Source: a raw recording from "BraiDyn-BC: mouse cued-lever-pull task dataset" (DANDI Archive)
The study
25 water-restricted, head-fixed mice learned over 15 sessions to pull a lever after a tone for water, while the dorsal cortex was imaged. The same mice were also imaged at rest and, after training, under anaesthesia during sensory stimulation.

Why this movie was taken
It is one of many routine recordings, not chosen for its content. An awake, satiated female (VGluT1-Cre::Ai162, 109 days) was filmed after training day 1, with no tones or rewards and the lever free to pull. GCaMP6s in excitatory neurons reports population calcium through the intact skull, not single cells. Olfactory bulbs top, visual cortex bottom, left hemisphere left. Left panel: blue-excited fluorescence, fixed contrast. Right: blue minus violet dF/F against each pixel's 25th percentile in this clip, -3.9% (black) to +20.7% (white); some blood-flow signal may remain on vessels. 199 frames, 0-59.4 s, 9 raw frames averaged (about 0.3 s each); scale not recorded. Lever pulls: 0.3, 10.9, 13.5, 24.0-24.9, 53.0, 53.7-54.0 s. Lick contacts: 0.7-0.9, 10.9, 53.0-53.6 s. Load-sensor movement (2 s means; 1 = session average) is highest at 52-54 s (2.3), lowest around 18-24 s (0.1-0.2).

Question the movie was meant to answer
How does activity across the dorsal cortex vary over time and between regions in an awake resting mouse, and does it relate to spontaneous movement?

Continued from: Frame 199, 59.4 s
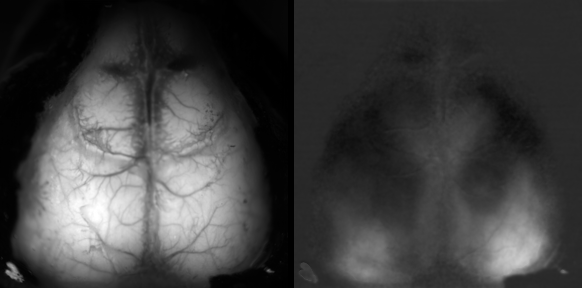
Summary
Excitatory neurons across the dorsal cortex are linked within each hemisphere, across the callosum and through the thalamus, and arousal systems change their activity together. GCaMP6s reports this as slow population calcium. In this mouse, activity moved through a few recurring, mostly bilateral states. Pulls at 0.3 and 10.9 s came with brain-wide rises; bright midline veins show that movement added a vascular or motion signal. As these and later pulls (13.5, 24.0–24.9, 53.0–54.0 s) played out, limb–trunk somatosensory cortex and then the olfactory bulbs became prominent while frontal cortex drained. A body movement at 32–34 s, without a pull, started the same sequence. Deep troughs followed several pulls (15.6, 27.0, 55.8 s). Without recorded pulls or licks, frontal–orofacial cortex activated just before visual cortex at 6.3–6.9, 20.1–20.7, 29.1–29.4 and 42.3–42.6 s, but visual surges at 4.5, 22.5 and 33.6 s began with frontal cortex near or below baseline. Retrosplenial cortex joined frontal cortex at 31.2–31.8, 44.4, 50.4 and 58.2 s. During the stillest period (about 18–24 s), frontal, retrosplenial and visual activity continued strongly, so the resting cortex was never uniformly quiet. The recording ended in a visual surge.

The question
The movie answers it partly. Variation over time and between regions is clear: frontal cortex leads at 0.0 s, nearly all areas rise at 10.8 s, the bulbs dominate at 33.0 s, medial posterior cortex remains at 43.2 s, and visual cortex dominates at 46.5 and 59.4 s. Limb–trunk and bulb activity relate to movement most convincingly: they peak after pulls, and across the minute they follow the load sensor (correlation about 0.5–0.6 in 2 s means). They do so too in three other resting clips, one from this mouse. Frontal activity does not follow the load sensor here (0.03–0.07), nor does visual activity (0.01–0.12), although visual activity did in the other clips. The frontal lead before pulls (10.2, 23.4 s) was missing at 13.2 s. Five pull episodes, unrecorded face and eye movement, residual blood-flow signal and slow sensor decay prevent a causal answer.

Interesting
1. The olfactory bulbs brighten about 0.3 s after limb–trunk cortex, both after pulls (24.9 then 25.2 s; 54.0 then 54.3 s) and without one (32.1 then 32.7 s); over the whole clip the correlation at that lag is 0.82. Away from pulls it is only about 0.3, and one other mouse shows it weakly. Mitral and tufted cells, which express VGluT1, may be responding to sniffing with body movement: sniff bursts raise bulb fluorescence even in clean air [PMC3610170]. I am fairly sure of the order, but not of the cause. Nasal airflow recording, and naris block, would test it.

2. Retrosplenial strips pair with frontal cortex while one or both visual areas are low (31.8, 44.4, 50.4 s), yet at other times they rise with visual cortex (18.9, 20.7 s). This could be a hub switching between transient long-range networks, or shared thalamic drive. I am moderately sure it is neural, because the pairing is selective. Longer recordings with haemodynamic regression, then silencing one area, would test it.

3. Visual cortices sometimes separate between hemispheres: the right was lower at 0.0, 27.3 and 33.0 s, the left at 36.6 s and for most of 15.9–18.3 s, and the right was stronger at 59.4 s. Lateralised visual input or local blood-volume differences could explain this; confidence in a neural cause is low to moderate. Eye tracking, darkness and a calcium-insensitive fluorophore control would separate them.

